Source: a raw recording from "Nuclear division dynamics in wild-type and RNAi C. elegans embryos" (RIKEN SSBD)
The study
A collection of 3D time-lapse DIC recordings of early C. elegans embryos, either wild type or with one gene silenced by RNAi, made to measure nuclear division dynamics.

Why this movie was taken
It is one of several wild-type (N2) recordings in the collection, with no gene silenced and no treatment stated. It was not chosen for what it shows and may be uneventful. Imaging is label-free DIC, so there are no fluorescent markers; contrast comes from differences in refractive index. The six panels (three across, two down) are six focal planes of the same embryo, 3.5 µm apart, in reading order, so a nucleus can pass from one panel to the next. Material between or beyond these planes may be missed. There are 180 frames, 40 s apart, from 0 to 119.3 min; time since fertilisation is not recorded. Scale is given as 0.158 µm per pixel; whether this applies before or after the frames were shrunk is not stated. Anterior is not marked. Each frame was divided by its median brightness, so overall brightness changes between frames are not meaningful. Eleven frames are missing from this copy and are black.

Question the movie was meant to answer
When and where do nuclei divide in an untreated early embryo, and how do their number, position and timing change over the recording?

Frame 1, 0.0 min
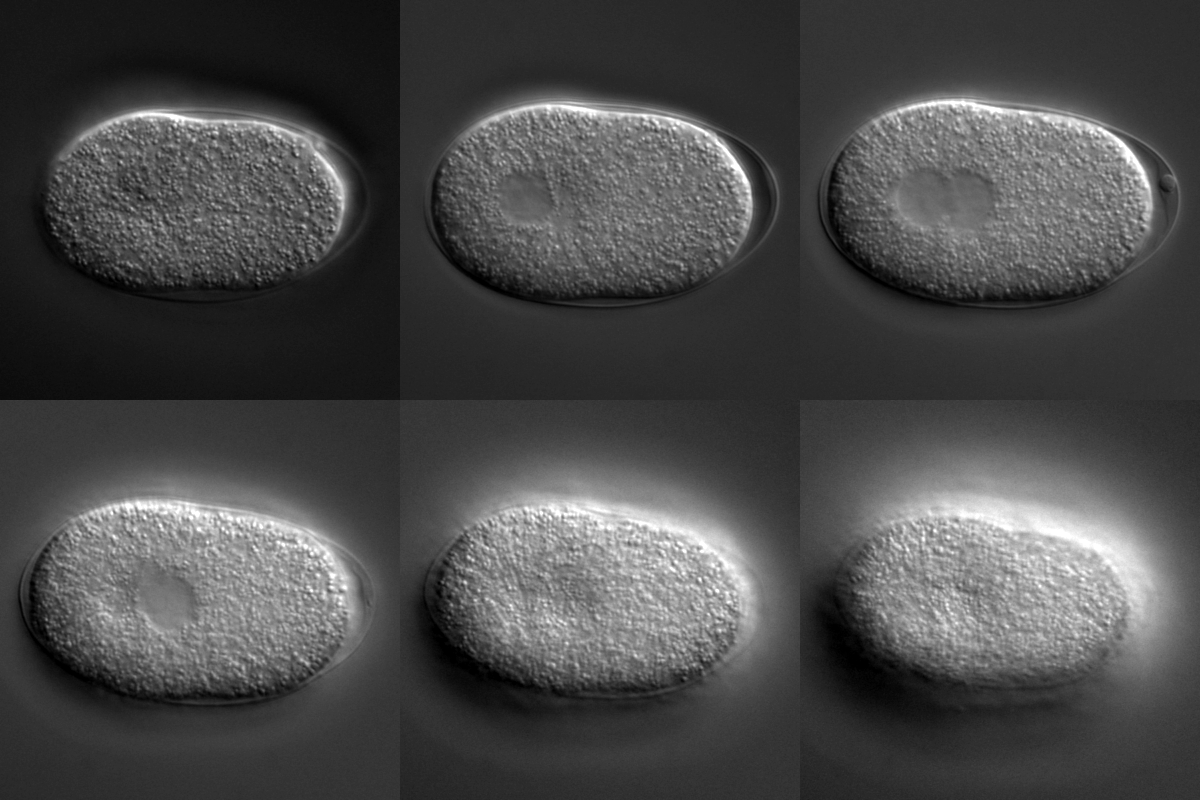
This is a one-cell *C. elegans* embryo, a fertilised egg packed with yolk granules inside a stiff eggshell. Nuclei show up in DIC as smooth areas because they exclude the granules. After meiosis, the egg and sperm each contribute a haploid pronucleus, and the sperm also brings the centrosomes. In other work, the maternal pronucleus migrates to the paternal one in the posterior half. The joined pair then centres and rotates, and a spindle pulled toward the posterior by cortical dynein divides the zygote into a larger AB and a smaller P1. The later, lineage-specific divisions are what this untreated recording can time and map.

The zygote has completed pronuclear meeting but has not entered visible mitosis: two intact pronuclei press together, with a seam between them. They lie roughly along the long axis but at slightly different depths, since each also appears alone in one of the neighbouring planes. The pair sits about a third of the way from one end, so centration is probably still to come. A small body in the gap at the opposite end looks like a polar body, which usually marks the anterior. Together these suggest that the pronuclei lie in the posterior half. The shallow cortical dent may be a relaxing pseudocleavage furrow.

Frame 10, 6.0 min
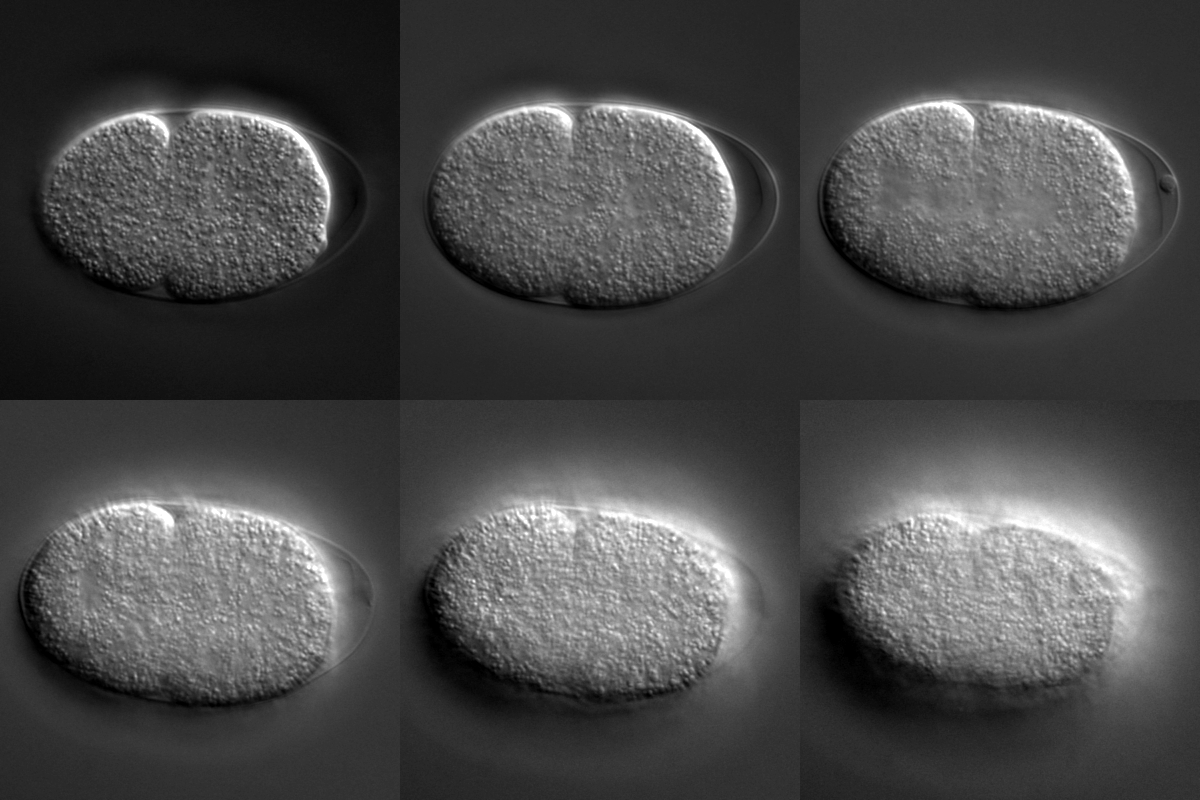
The zygote has gone through its first mitosis and is now in cytokinesis. By 2 min the pronuclei had centred, and the clear nuclear area spanned most planes, so the pair probably rotated from lying along the long axis to being stacked in depth. In other work, this rotation aligns the two centrosomes anterior to posterior. Granules radiating around the area fit growing asters. The nuclear outline blurred by 2.7 min, consistent with envelope breakdown, and by 4 min a granule-free, elongated spindle area lay along the long axis.

Two clear zones on either side of the furrow now mark the separated spindle poles and probably the chromosome sets, with no round nuclei yet. The furrow appeared between 5.3 and 6 min and cuts deeper on one side, probably driven by an actomyosin ring. It lies off-centre, away from the polar body, so the smaller side should become P1, as posterior spindle pulling would predict. The earlier dent had gone by 2 min, supporting a relaxing pseudocleavage furrow.

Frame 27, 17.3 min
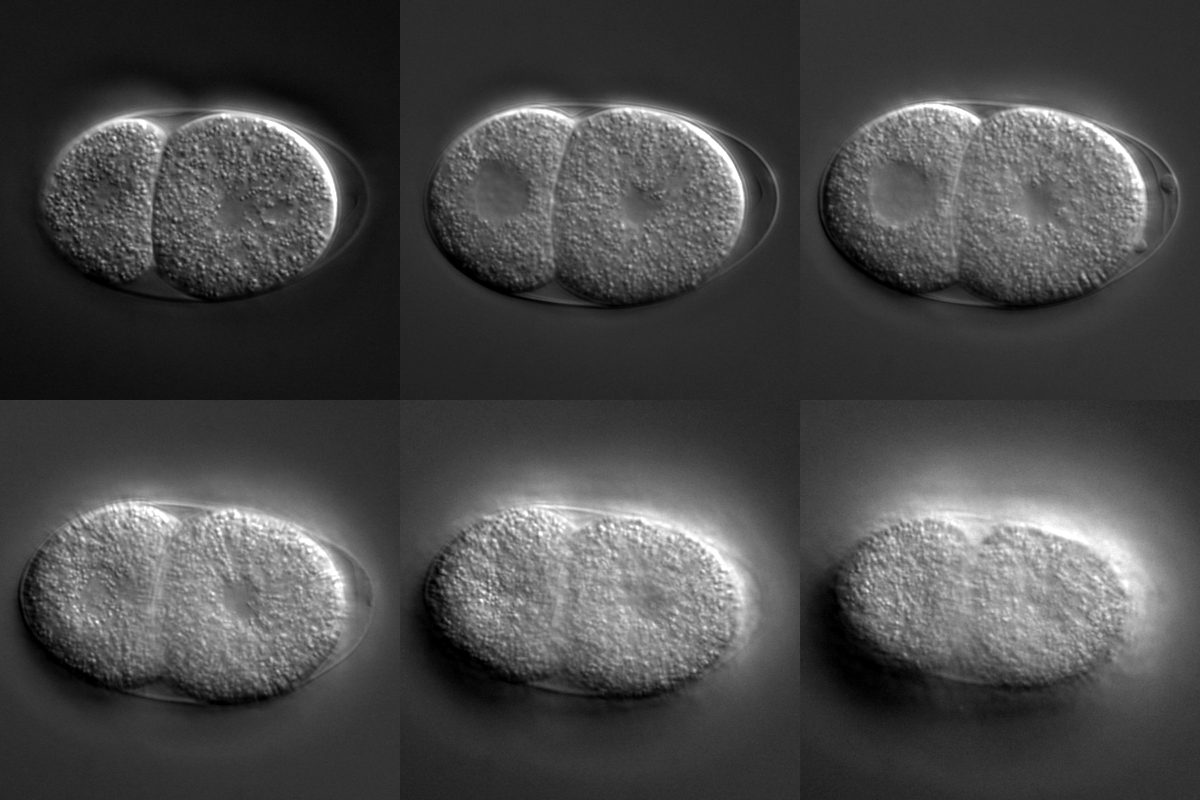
The embryo has completed its first asymmetric division, and AB is now entering mitosis ahead of P1. The furrow had closed into a continuous boundary by 8 min. Round nuclei re-formed in both daughters between 8 and 12 min as envelopes enclosed the separated chromosomes, then swelled through 15.3 min, consistent with nuclear import and DNA replication. The larger cell lies beside the polar body, supporting its identity as AB.

By 17.3 min AB's nucleus has lost its round outline, leaving an irregular clear area with granules radiating around it. The outline was already shrinking at 16 min and ragged by 16.7 min, which suggests envelope breakdown then and growing spindle asters. Clear material spans several planes, so the spindle may be tilted in depth, but its axis is not yet certain. P1's nucleus remains large and smooth-edged.

In other work, AB leads by about two minutes because it inherits more PLK-1, which promotes mitotic entry, while the replication checkpoint delays P1 (PMC7859328). AB also bulged toward P1, but the bulge appeared by 12-13 min, peaked near 15 min and was flattening by 17.3 min. It therefore came before AB's envelope broke down and is not simply mitotic rounding; AB's cortex or internal pressure probably pushed harder than P1's during interphase.

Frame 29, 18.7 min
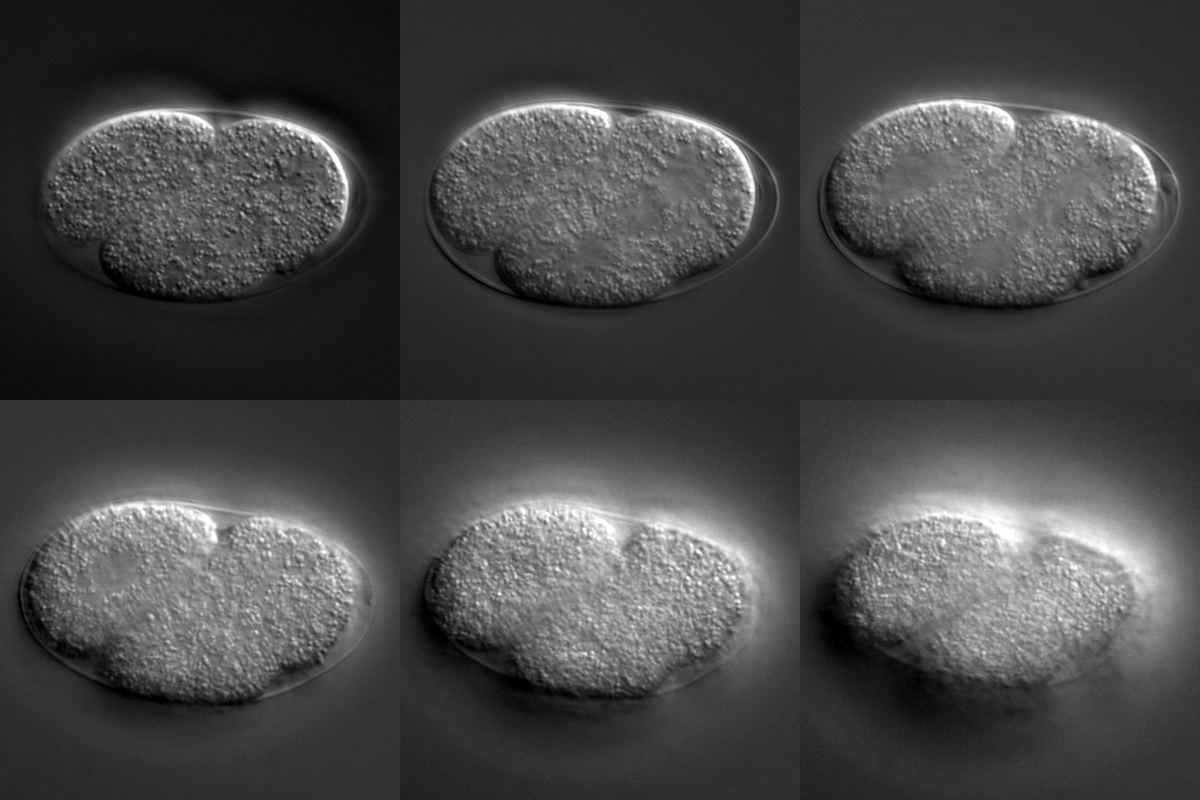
AB has entered late anaphase and begun cytokinesis, while P1 is now following it into mitosis. AB's two granule-poor zones, one near the polar body end and one on the opposite flank toward P1, mark the separated spindle poles and probably the chromosome sets. They lie obliquely across the embryo, and a notch between them on AB's outer side is probably the start of its furrow, so far visible mainly on that side.

AB has lengthened along this tilted axis, pushing one flank past P1 and turning their once-transverse boundary diagonal. In other work, AB's spindle forms crosswise and then skews. Confinement by the eggshell was the older explanation, but changing the chiral cortical flow changes the skew rate without changing spindle elongation, so flow pushing against the shell probably contributes (PMC7394549). The half sliding over P1 should become ABp, marking the future dorsal side, and the other half ABa.

P1's round nucleus has given way to an irregular, blurred clear area, suggesting envelope breakdown since 17.3 min. This directly supports the AB-first order.

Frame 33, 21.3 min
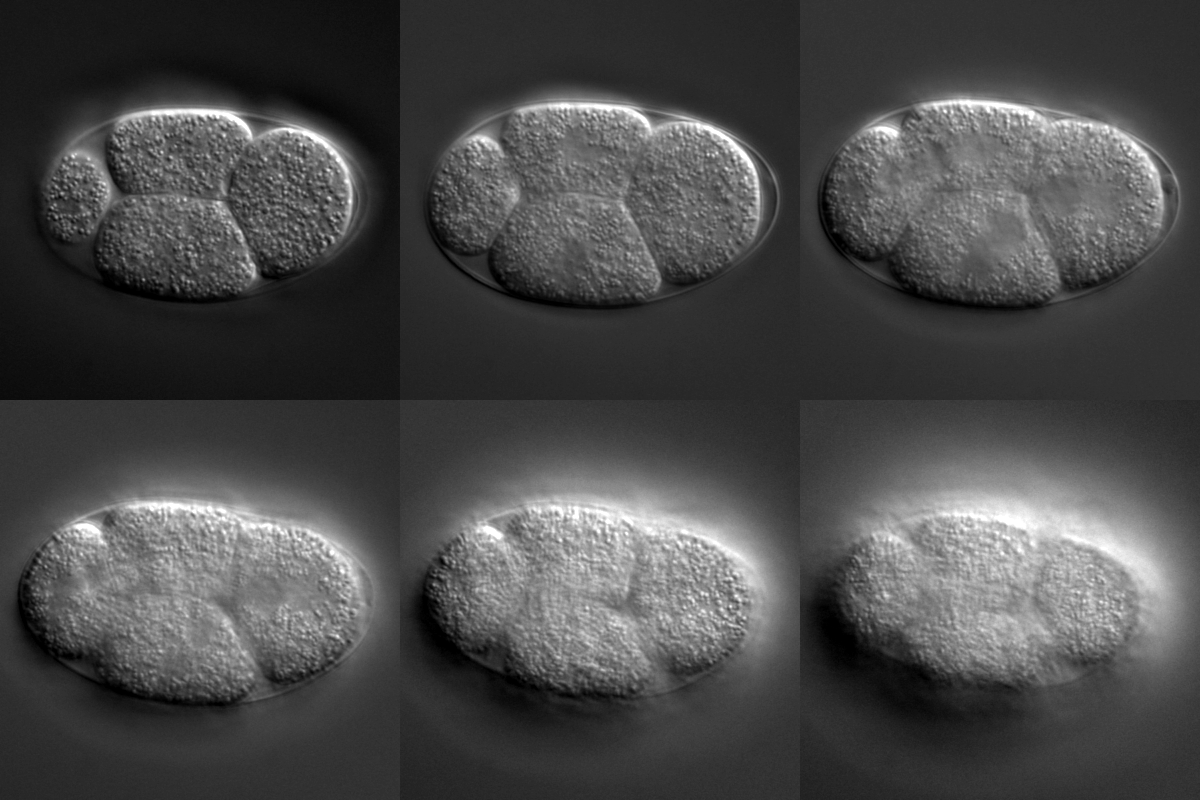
The embryo has gone from two cells to four: AB finishes cytokinesis first, then P1 divides. By 20 min AB's oblique furrow has separated ABa, at the polar body end, from ABp in most planes, confirming that the earlier notch was its furrow. P1 is still a single cell at 20.7 min, stretched along the embryo's long axis. By 21.3 min a transverse furrow splits off a smaller end cell, P2, from EMS, although they may still be joined in the middle planes.

P1's furrow trails AB's by roughly two minutes, preserving its lag in mitotic entry. In other work, P1's centrosomes rotate onto the long axis, so its spindle can segregate germline determinants into P2.

Oblique AB division within the eggshell has produced the diamond arrangement. ABp appears to touch P2 in the deeper planes, where P2 would normally signal to it through Notch. Irregular clear patches in ABa and ABp are probably re-forming nuclei, not yet round.

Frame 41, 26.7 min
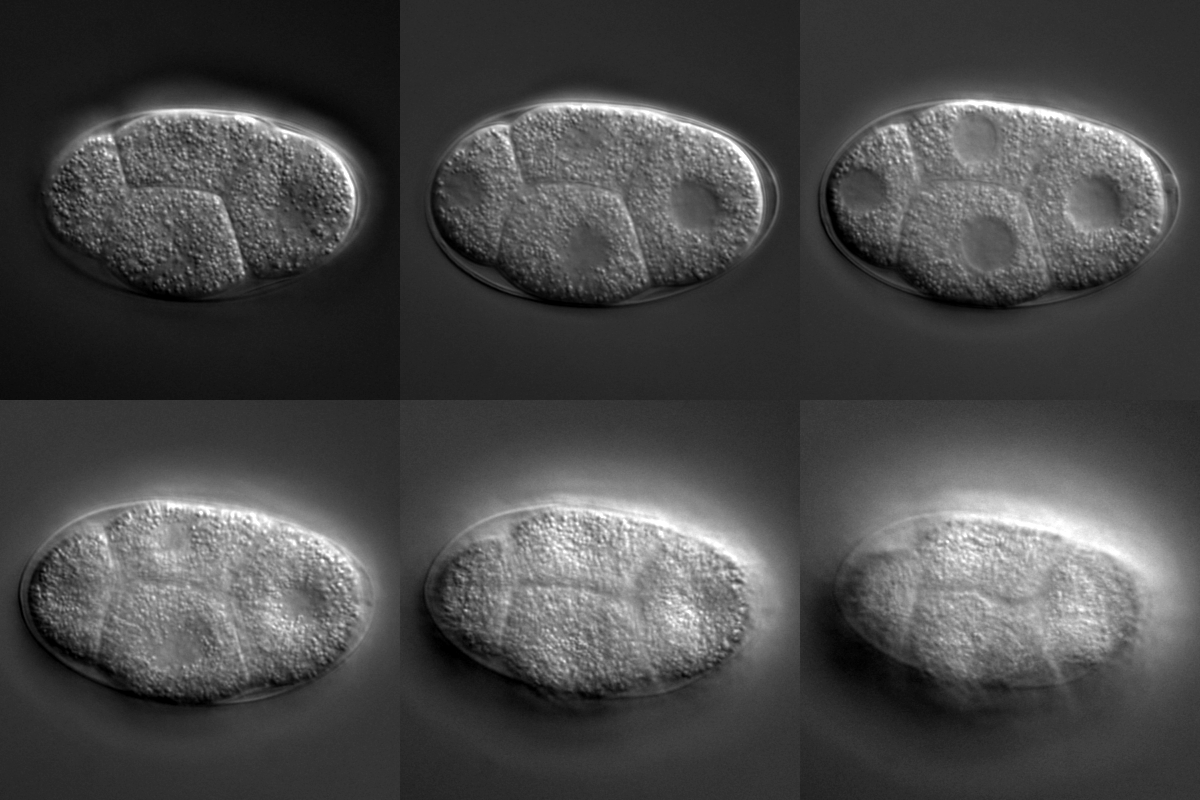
The four-cell embryo has finished cytokinesis and is in interphase. All four blastomeres have rebuilt nuclei, and none is dividing yet. The irregular clear patches became small round nuclei between about 22 and 24 min and had swollen into large, smooth-edged spheres by 26.7 min, as expected from import through new nuclear pores and DNA replication. ABa and ABp now have somewhat larger nuclei than EMS and P2, consistent with the AB pair's head start and larger inherited nuclear volume. ABa's nucleus re-formed near its contact with the other cells and moved about 5 µm outward, toward the anterior, to the cell's middle by 24 min. ABp's nucleus also started on its ABa-facing side and moved back. The sister nuclei therefore drew apart, probably through microtubule-based centring.

The cells also relaxed against one another. At 21.3 min P2 and ABa were rounded, with clefts beside them; by 26 min P2 had flattened broadly against EMS and ABp. Probably cortical tension fell after mitosis and E-cadherin (HMR-1) adhesion widened the contacts. P2 is now separate from EMS, and its clearer contact with ABp strengthens the case that Notch signalling is possible, though this movie cannot show it.

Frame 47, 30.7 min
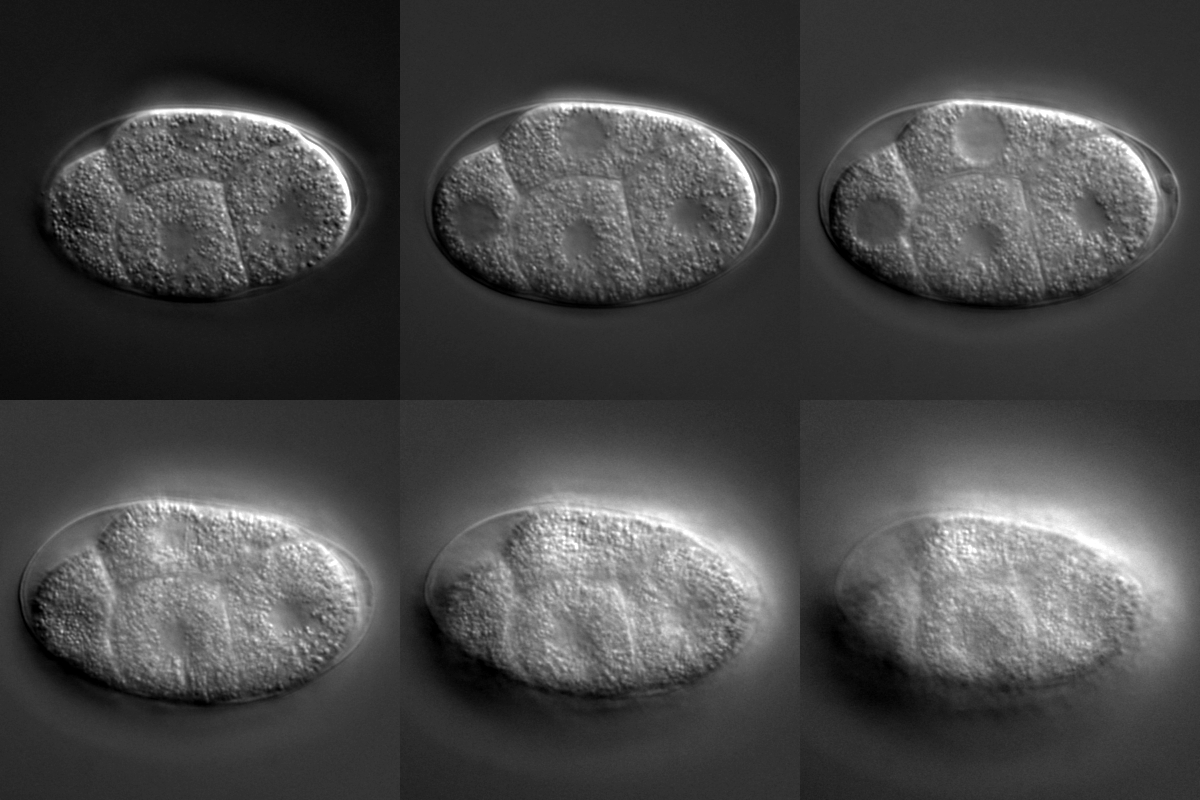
ABa and ABp are now entering mitosis together, ahead of EMS and P2. Their nuclei, large and sharply round at 28 min, lost their smooth outlines by 30 min and are now smaller, irregular clear areas with granules crowding inward. This suggests envelope breakdown roughly 13 min after AB's own, with the sister cells' shared cytoplasm probably keeping them in step. EMS and P2 keep round, intact nuclei, so the P1 lineage's lag persists.

The AB clear areas extend through several planes, as if the spindles are forming partly in depth. With ABp dorsal and EMS ventral, depth is roughly the left–right axis, along which AB spindles usually lie in other work, but no poles are resolved yet.

The cells also shifted, mostly by 28 min, before the nuclear outlines were lost. P2 slid along EMS toward ABp's side, opening a space under the shell at the EMS–P2 corner, while the ABp–EMS boundary arched toward EMS. Changing cortical tension and adhesion probably drove this.

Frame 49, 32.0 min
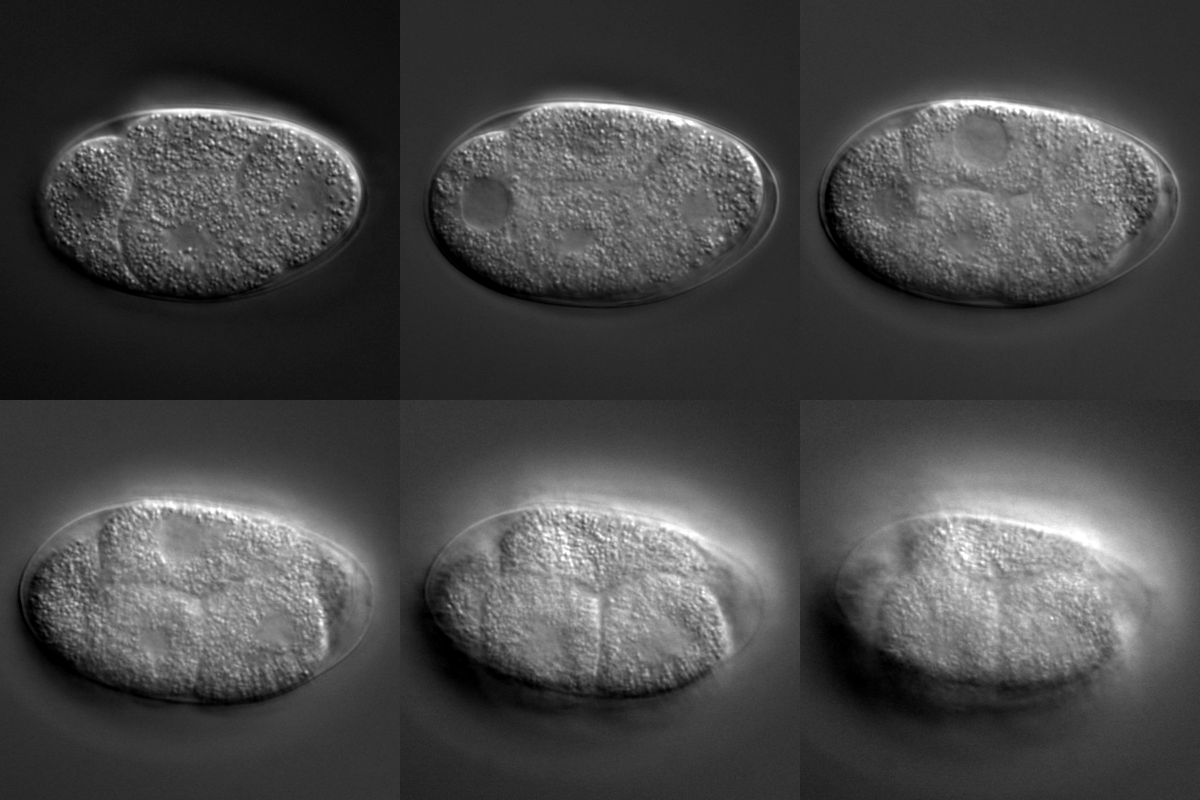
ABa and ABp have gone into anaphase, elongating mainly in depth along the likely left–right axis. ABa now has granule-poor zones in both the shallow and deep planes but not clearly between them, which fits separated spindle poles. ABp looks similar but less clear-cut. This supports the earlier reading of spindles forming in depth; no furrow is resolved.

The divisions are also skewing. ABa's shallow half has moved toward the anterior shell, while its deep half has swung posteriorly and dorsally, leaving a gap beneath the shell. The deep ABa–ABp boundary has moved posteriorly too, mostly by 31.3 min. In other work, chiral actomyosin flows tilt these divisions so left daughters lie ahead of right ones, setting body handedness. This skew is probably that event, but the stack's depth direction is unstated.

ABp probably pushes P2 aside, as P2's nucleus has shifted to shallower planes, while EMS spreads anteriorly over deep ABa. Both retain round nuclei, so they still lag.

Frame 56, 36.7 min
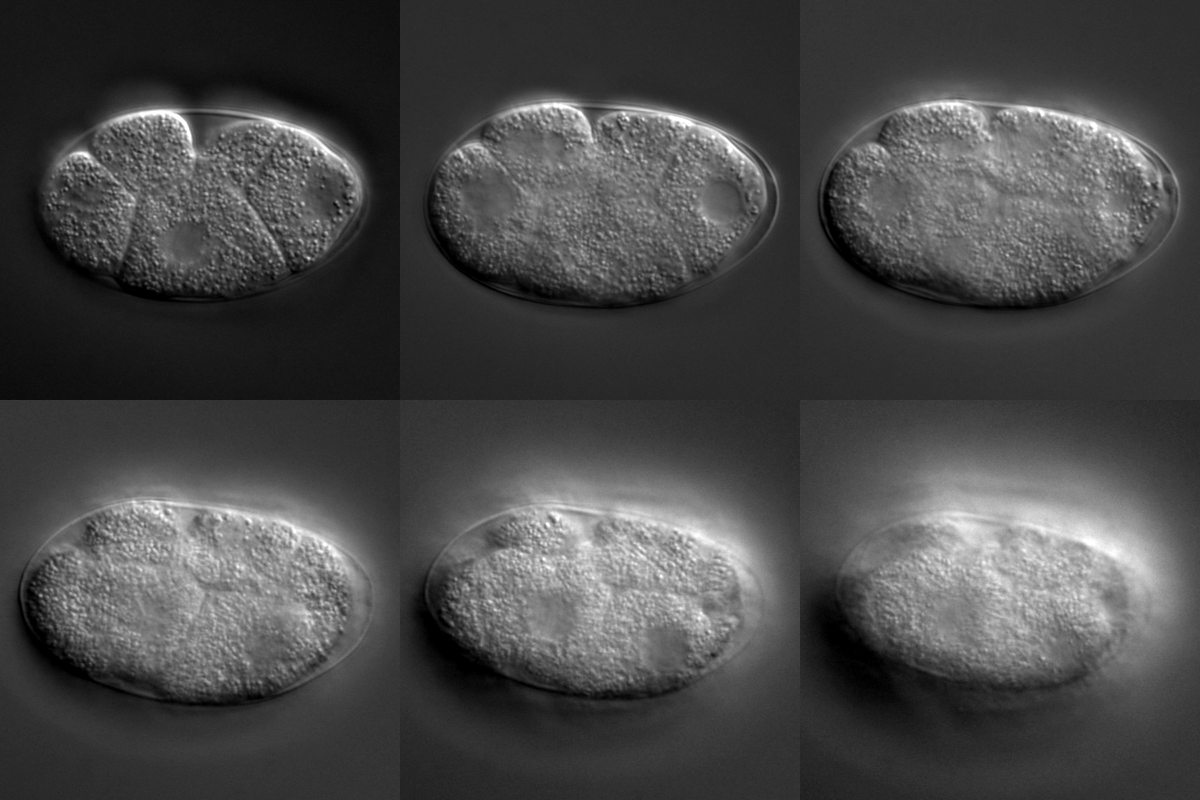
EMS is now dividing into MS and E, while the completed AB divisions have left four daughters in interphase. EMS's nucleus lost its sharp outline after 32 min and became a long clear zone parallel to the embryo's long axis by 34.7 min, consistent with anaphase. A shallow ventral notch at 35.3 min then deepened quickly, splitting a rounded posterior E half from an anterior MS half, though separation in the middle planes is not clear. In other work, Wnt and Src signals from P2 align this spindle and make E the gut founder.

All four AB daughters have nuclei, two in shallow planes and two deep. The deep pair still lies posterior to the shallow pair, so the skew has persisted through cytokinesis. Anterior tissue has also refilled much of the deep gap beneath the shell.

P2's nucleus, still round at 34.7 min, is now blurred, probably as its envelope breaks down. The order is therefore AB daughters, EMS, then P2.

